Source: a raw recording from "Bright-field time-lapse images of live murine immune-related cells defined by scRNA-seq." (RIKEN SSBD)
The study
Single live mouse cells were filmed in bright field, then isolated by an automated cell picker and profiled by single-cell RNA sequencing, which gave each cell its type. One set covers three lines (T cell, leukemia, hematopoietic progenitor); the other covers primary CD4+ T, CD8+ T and B cells from blood.

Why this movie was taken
It is one of many recordings in a collection pairing each cell's images with its sequencing-defined type, and was not chosen for any event. It shows one cell typed as the T cell line, apparently imaged in a mixture of the three lines (inferred from the file name). Greyscale transmitted light, Nikon Ti2-E, 20x, one focal plane; no reporter, so brightness is optical contrast and depends on focus. 30 frames, 1 min apart, 0 to 29 min. The field is a 32 x 32 µm crop, enlarged 4x (0.08 µm per pixel as shown; original 0.32), with fixed contrast and no frames dropped or averaged. The crop appears re-centred on the cell each frame, so travel cannot be read from position. No treatment is recorded; medium, temperature and substrate are unknown.

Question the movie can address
What do the cell's outline, size, edge and internal texture look like over 29 min, and do they change?

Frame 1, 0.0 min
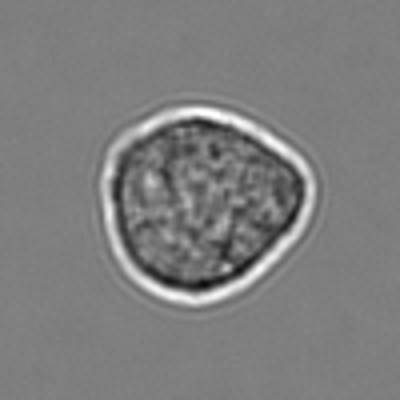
This is a single mouse T-line lymphocyte, later picked and sequenced, whose RNA profile gave it its identity. In lymphocytes generally, a large nucleus fills most of the cell, surrounded by a thin rim of cytoplasm holding mitochondria, vesicles and ribosomes. Beneath the membrane, an actomyosin cortex sets the outline: even tension rounds the cell, while local actin assembly or uneven contraction lets it extend, polarise or crawl. The recording asks how stable that outline and the interior are over half an hour, without any recorded stimulus.

At the start the cell is intact and mildly asymmetric. It measures about 14 to 15 µm across, much larger than a resting blood T cell (roughly 6 to 8 µm) and in keeping with a growing, cycling line. One side narrows to a blunt corner between two flattened flanks, so cortical tension or adhesion is probably uneven, though a single frame cannot tell a forming front from a trailing end or a passive shape. The edge is smooth and continuous, with no blebs, thin protrusions or cleavage furrow. The interior is finely granular, as expected of organelles and chromatin, but unlabelled contrast at one focal plane does not resolve a clear nuclear border, so cell-cycle stage stays open.

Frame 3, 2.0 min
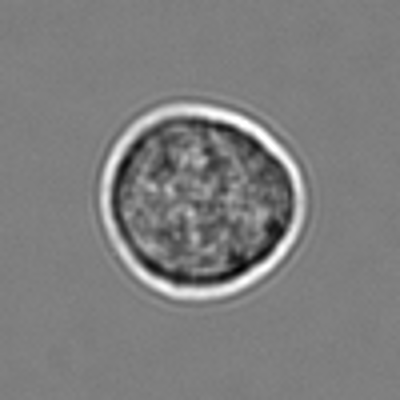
The cell is rounding up by drawing in its blunt corner while the rest of the body moves the other way. In the first minute the corner retreats by about 1.7 µm against the faint, fixed texture of the background, and the opposite side moves out by about 1.2 µm. The flank beneath the corner bows outward, mostly in that same minute. The long axis shortens by roughly 0.7 µm by 2 min while the overall size changes little, so this looks like a redistribution of shape more than a loss of volume. If the dish held still, the corner was on the trailing side, probably a weak attachment or a stiff, contracted patch letting go. Even cortical tension returning to the flanks would give the same outline. This weakens the idea of the corner as an advancing front.

The granular interior rearranges from minute to minute, as expected if organelles are moving, though rotation or small focus shifts could do the same. Dark material gathers against the bowed flank, resolving into two patches by 2 min; these may be vesicles or a locally thicker cortex. The edge remains continuous, without blebs.

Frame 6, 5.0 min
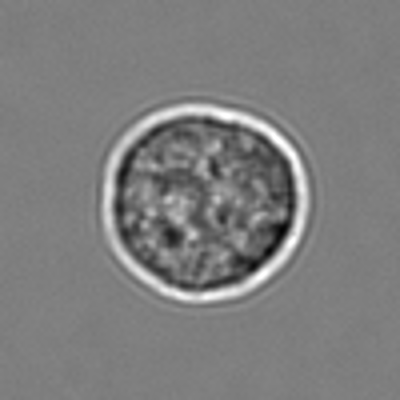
The cell's cortex keeps shifting its tension from place to place, and the cell ends this interval close to round. The rounding was not steady, which corrects my earlier reading of a simple relaxation: the blunt corner sharpened again at 3 min, making the cell egg-shaped, and had broadened by 4 min as a shoulder and flattened flank appeared on the opposite side. By 5 min both have largely smoothed out, leaving a shallow dent along one edge. Overall size barely changes, so the cortex is probably redistributing a fixed volume through brief, local actomyosin contraction and release. No deformation lasts long enough to suggest stable polarity.

Dark material stays against the same flank, though fainter at 4 min, and forms a nearly continuous band by 5 min. That persistence argues against large whole-cell rotation. Deeper inside, dark spots about 1 µm wide come and go, perhaps vesicles or organelles crossing the focal plane, but at one-minute spacing they cannot be followed individually.

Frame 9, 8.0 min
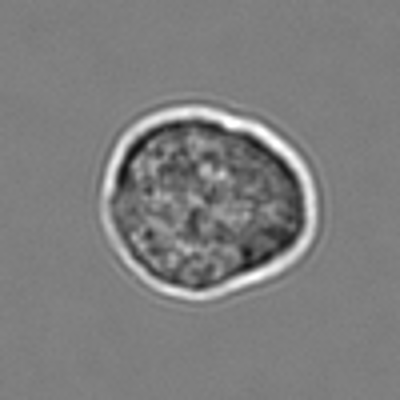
The cell is polarising weakly, with its body moving off and a broad, blunt lobe left behind. From 5 to 8 min the side away from the lobe advances by nearly 2 µm against the fixed background texture, while the lobe's tip follows in the same direction by only about 1 µm. At 6 min a shallow dent marks the advancing side; it has filled out by 7 min, and by 8 min the long axis has grown by roughly half a micrometre while the short axis has narrowed by about 0.3 µm and the flanks beside the lobe have flattened. The lobe is thus a lagging end more than a protrusion pushed outward. Contracting flanks at the rear probably squeeze cytoplasm toward the other side, though a weak attachment holding the lobe back would look the same, as would actin assembly driving the advancing side.

The dent noted at 5 min has deepened into a small notch beside the lobe, and the lobe takes up the side of the earlier corner. This softens my remark that no deformation persists: the cortex seems to favour one trailing place.

The dark band stays against its flank through 7 min, then breaks into patches, some lying about 1 µm inside, as that flank turns slightly concave. Vesicles shifting or a change in edge optics would both fit.

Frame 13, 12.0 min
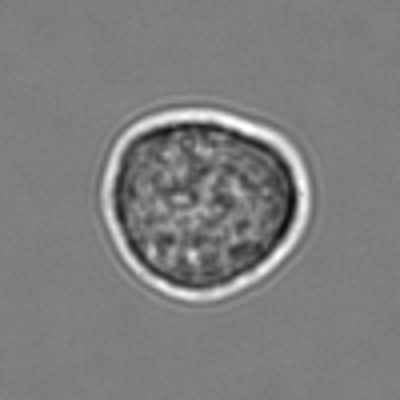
The cell holds its weak polarity for about three minutes, then lets it go by drawing in its trailing lobe. The lobe stays on the same side from 8 to 11 min, with the cell most elongated at 9 min and both flanks nearly straight at 10 min. By 12 min the lower flank has bowed outward, the lobe has broadened and the long axis is about 1 µm shorter. Most of the change is at the lobe, whose tip moves in by about 1.3 µm between 8 and 12 min, half of it in the last minute. Contraction behind the body, or release of a weak attachment, would both retract a rear this way; relaxation of the flanks could add to it.

The cell has now moved nearly 4 µm from its starting place against the background texture, away from the lobe. That is about 0.3 µm per minute, far below the speeds above 10 µm per minute reported for migrating immune cells (PMC11520405), so this is slow drift or creeping with the lobe at the rear.

The notch smooths out by 9 min, returns at 11 min and leaves a shallow dent at 12 min, so this seems to be a site of repeated contraction rather than a fixed crease. Opposite the lobe, a shoulder and flatter side appear by 11 min.

Dark patches about 1 µm wide remain just inside the lower flank even as it bows out. This favours clustered vesicles or organelles over the edge optics I suggested earlier.

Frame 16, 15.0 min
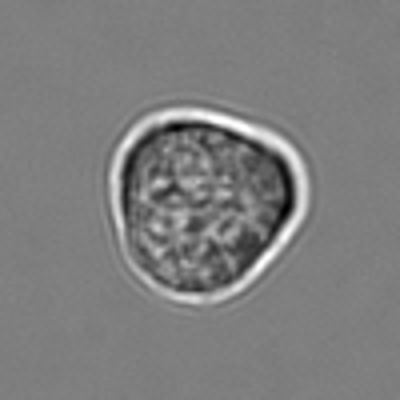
The cell's cortex tightens again, now along three sides instead of two, and the cell changes its direction of movement. The outline becomes a rounded triangle: the lower flank, which had bowed out at 12 min, begins to straighten at 13 min and is nearly flat by 15 min, the flank above the lobe flattens too, and the body narrows by about 0.7 µm between the lobe and the opposite side. A blunt bulge forms at the cell's lower end. Against the background texture the whole cell travels a little over 2 µm toward that bulge, its lower edge advancing and its upper edge following by nearly the same distance, so the bulge is on the leading side. Contracting cortex is probably pushing cytoplasm into the softer lower corner, though actin assembly there could drive it too. The thinner, fainter edge near the bulge by 15 min leaves room for slight tilting as well. The original lobe persists, so the release at 12 min was only partial, and with several corners the cell now has no clear single axis.

Dark material still lies inside the lower flank, broadening to about 2 µm by 15 min, perhaps as organelles crowd against the flattened cortex. A sharp dark spot about 1 µm wide appears deeper inside at 14 min, with a branched dark shape nearby a minute later; an organelle crossing focus is likely, but its identity is open.

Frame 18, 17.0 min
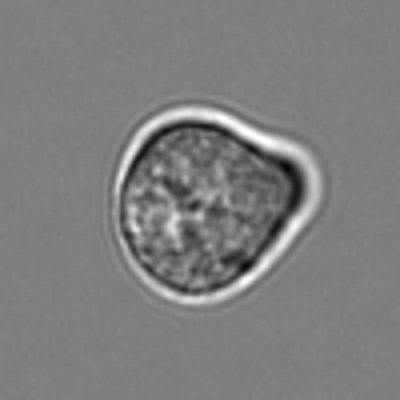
The cell repolarises, resolving the three-cornered shape of 15 min into a single axis along its original lobe. It first moves about 1 µm further toward its lower end by 16 min, then turns and shifts away from the lobe by 17 min, the side opposite the lobe advancing by nearly 1 µm. At 16 min a sharp notch cuts into the flank above the lobe; by 17 min it has widened into a smooth concavity. The lower flank stays taut, the lobe narrows and the cell lengthens by about half a micrometre, while the opposite side rounds out and the lower bulge blends into the body. Local cortical contraction at the lobe's base probably pinches it off from the body and drives cytoplasm forward, though a weak hold on the lobe could also stretch the cell. The lobe's return at the same place strengthens the idea of a lasting specialised site. Because the body again moves away from it, a rear is more likely than a front.

The edge over the lobe turns wide and dim from 16 min while the opposite edge becomes thin, so the cell is probably tilting, with its two ends at different heights. The lobe's interior looks finer and more even than the coarsely granular body, perhaps because larger organelles are excluded, though tilt could do this too. A straight dark bar about 4 µm long crosses the body only at 16 min. An elongated organelle or nuclear fold in focus is possible; its brevity and the cell's shape argue against a metaphase plate.

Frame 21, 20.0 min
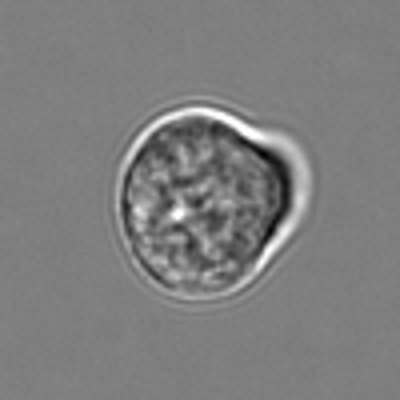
The cell keeps its axis for two more minutes, then pulls in at both ends. By 18 min the body has moved on by more than 1 µm, away from the lobe, and the cell is at its longest since 11 min; the notch above the lobe is sharpest and the lower flank runs straight to a corner at the cell's lower end. By 19 min the lobe narrows to a blunter point and that lower corner rounds off; by 20 min the lobe is broad and shallow, and the long axis is about 1 µm shorter. The lobe's tip draws in and the opposite side falls back, each by roughly 0.7 µm, so the cell stops advancing as it shortens. Flank tension has probably eased, letting cytoplasm flow back toward the lobe while the lobe itself shortens. The notch still persists, so the release is incomplete.

The rim over the lobe is still wide and dim, as it has been since 16 min, and the rim around the rest of the cell thins further, most of all opposite the lobe and along the lower end. A steady tilt or a change in the cell's height would explain this and could exaggerate the lobe's shortening, although a thin, organelle-poor margin on the lobe remains possible.

Coarser granules reach closer to the lobe by 20 min, weakening the idea of lasting organelle exclusion there. The dark cluster inside the lower flank fades, through dispersal or loss of focus.

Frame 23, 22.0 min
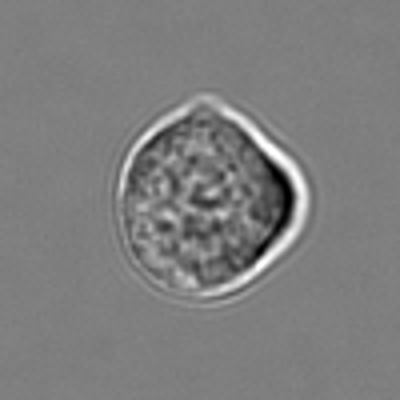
The cell opens a second soft spot in its cortex and begins to move toward it, so its single axis gives way to two corners. At 21 min the notch above the lobe flattens into a straight flank and the cell's upper end starts to narrow. By 22 min that end has drawn into a small, blunt tip, about 2 µm wide and reaching out by somewhat under 1 µm, with the cortex on both sides nearly straight. Against the background texture the upper edge advances by nearly 2 µm over these two minutes, and the lower edge follows by about 1 µm, so the tip is on a leading side, unlike the lobe. Contracting flanks have probably squeezed cytoplasm into a softer patch between them. A local burst of actin assembly or a brief attachment pulling on the membrane could also make such a tip, but the edge stays continuous and no thin filament is visible.

The original lobe persists as a rounded corner, and its wide, dim rim sharpens again without clear lengthening. That favours a tilt out of focus, or a thin margin drawn back in, over a lasting spread edge.

Two dark spots about 1 µm wide stand out deep in the body at 21 min and are less distinct a minute later, consistent with organelles passing through focus.

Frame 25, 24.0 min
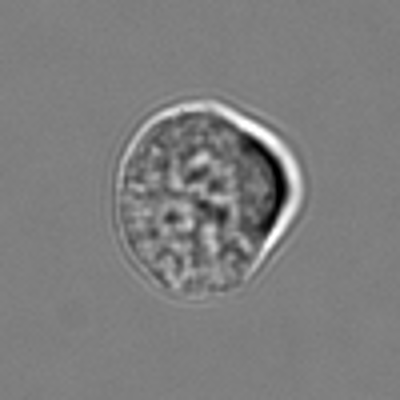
The cell moves up into its new tip, then reverses and heads toward its lower end. By 23 min a smooth dome replaces the tip, but the tip has not been pulled in: against the background texture the upper edge has gone slightly further forward, by about 0.6 µm, while the lower edge has come up by about 2 µm. The body has followed and filled out the tip, as happens when cytoplasm flows into a leading protrusion. Within the next minute the cell travels nearly 4 µm the other way. Its lower end leads and the cell lengthens along that direction by somewhat under 1 µm, with the flank below the lobe straight and the flank above flattened. Contraction of these flanks probably displaces cytoplasm downward, as when this flank tightened at 15 min. So large a step could also mean that the cell has slipped on a loose attachment or been nudged by the medium.

The edge around the lower end turns thin and faint by 24 min, which fits a tilt or a change in height. Behind the lobe, a finely textured zone about 3 µm deep stands apart from the coarsely granular body. This revives organelle exclusion as a temporary state, but the granules elsewhere cannot be matched with those of the minute before, so the cell may have turned or a different level may be in focus.

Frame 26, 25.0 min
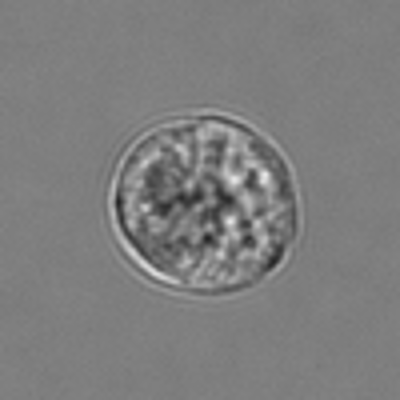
The cell jumps about 10 µm within a minute and arrives nearly round. It moves toward the side on which its lobe lay, by more than half its own diameter, after more than twenty minutes in which it had shifted about 7 µm in all, mostly the other way. The lobe, both straight flanks and the lower corner all disappear, leaving a body about 14 to 15 µm across. Earlier releases were partial and centred on the lobe; this one involves the whole outline.

A cell that loses a loose attachment and is carried or tumbles would behave this way: rolling 10 µm without slipping would turn a cell of this size by roughly 80 degrees, enough to take the lobe out of profile. Fast crawling is also possible, since migrating immune cells can exceed 10 µm per minute (PMC11520405), and so is a shift of the dish. The strong edge contrast over the lobe is gone, the rim is faint nearly all round, and a weaker bright arc lies on the lower side away from the direction of the jump, so the cell probably also changed height or tilt. Cortical tension may have evened out too, but the outline alone cannot show it. A swap to a neighbouring cell is unlikely, because the minute before shows empty space beside the cell and this one shows no second cell where it had been.

The finely textured zone has vanished too. A slight nick beside a dark patch roughly 1.5 µm wide marks the lower edge, but the outline stays continuous, without blebs.

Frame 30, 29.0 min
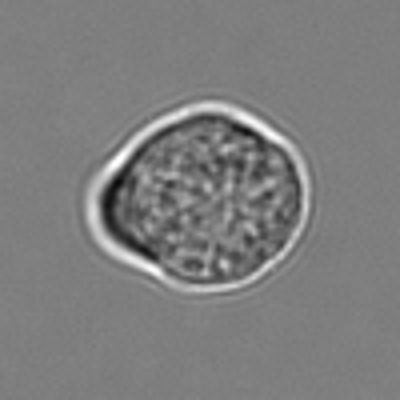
The cell stays close to round until 28 min, then appears strongly polarised one minute later, with its new lobe trailing. From 25 to 28 min its outline makes only small adjustments: a shallow dent at the lower edge at 26 min and a slight step above by 27 min, both largely smoothed by 28 min. The cell itself is less quiet, shifting about 3 µm toward its upper end between 26 and 27 min, when its granules also become unrecognisable from one minute to the next; it may be rolling on a loose hold. The bright arc on the lower side strengthens over these minutes.

At 29 min a blunt lobe projects from the side of that arc, between a straight upper flank and a slightly concave lower one. The cell moves nearly 4 µm in the opposite direction: its far side advances by about 4.6 µm while the lobe's tip follows by only about 2.5 µm, stretching the cell to about 16 µm, its longest. A lagging lobe behind an advancing body resembles the earlier episodes, but turned round, as if the cell had rebuilt its rear on the other side after changing direction. The same old lobe brought round by a roll remains possible.

The whole edge turns thick and bright and the coarse interior becomes finely granular in the same step, which contraction does not explain, so the cell probably also changed height or tilt. No second cell is in view, which makes a swap between neighbours unlikely. At 28 min a dark territory about 5 µm wide encloses paler rounded patches, possibly nuclear or vesicular. No division or blebbing is visible.

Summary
A lymphocyte's outline reflects the balance between contraction of its actomyosin cortex, actin assembly, adhesion and the contents it encloses. This T-line cell, about 14–15 µm across, changed shape repeatedly and also moved, as the faint, fixed background texture shows. It began with a blunt corner, which drew in as the body shifted away, sharpened at 3 min and had largely smoothed out by 5 min. From 8 to 11 min a lobe lagged on the same side while the opposite side advanced; the lobe was partly drawn in by 12 min. By 15 min the cell was three-cornered and moving toward its lower end. At 17 min it had a single axis again, with a concave flank beside the lobe; the lobe was shallower by 20 min. A small tip at 22 min led a short move and was filled out by the body at 23 min. Over the first 22 min the cell shifted about 7 µm, mostly away from the lobe. It then stepped nearly 4 µm at 24 min and about 10 µm, toward the lobe's side, at 25 min, where it looked nearly round. At 29 min it moved nearly 4 µm further and showed a lobe on the trailing side, roughly opposite the original. Local cortical contraction and release probably explains the slow cycles, but adhesion, actin assembly or tilting could contribute. The late jumps may include slipping or rolling.

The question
The movie answers partly. The outline clearly changes: a blunt corner at 0 min, a broad lobe at 8, a narrower lobe with a concave flank at 17, two corners at 22 and an oppositely placed lobe at 29. Length ranges from about 14 to 15.8 µm before 25 min and reaches about 16 µm at 29. The projected area falls by roughly 10% between 11 and 20–24 min, but part of this may come from the changing rim, and one focal plane cannot measure volume. The edge stays continuous, without clear blebs, thin filaments or a furrow. Its contrast is fairly even until about 15 min, then becomes strong around the lobe and thin on the opposite side, and is faint nearly all round from 25 to 28 min, which points to tilt or a change in height. The interior stays granular and rearranges between frames; at several steps, before and after 25 min, no pattern can be followed from one minute to the next. A swap to a neighbouring cell is unlikely, since none is in view before or after the jumps. Displacement can be judged against the background, to about 0.3 µm, but active crawling cannot be separated from passive movement or a shift of the dish.

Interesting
1. The lobe recurs on one side from 8 to 20 min, mostly lagging while the far side advances. It could be a uropod-like rear, as polarised leukocytes have (PMC2808253), or a weakly attached patch. Its trailing position is fairly sure; its identity is not, and its fine interior fits poorly with the endo-lysosomes that gather in T-cell uropods (PMC13503823). Label F-actin, myosin II and lysosomes live, keep the full field, and inhibit myosin.

2. The upper tip at 22 min leads a move of about 1.5 µm and is absorbed by 23 min. It may be pressure-driven or actin-driven. The order of tip, then body, is clear at one-minute spacing; the mechanism is a guess. Image membrane and F-actin every few seconds, with Arp2/3 or myosin inhibitors.

3. The cell jumps about 10 µm at 25 min, and the lobe at 29 min again trails, on the opposite side. It could be a rebuilt rear after a change of direction, or the old lobe on a cell that rolled. Confidence in the displacement is good; confidence in true reversal is low. Comparing neighbouring cells in the uncropped field would test for passive drift, and z-stacks with a centrosome label would separate turning from repolarising.

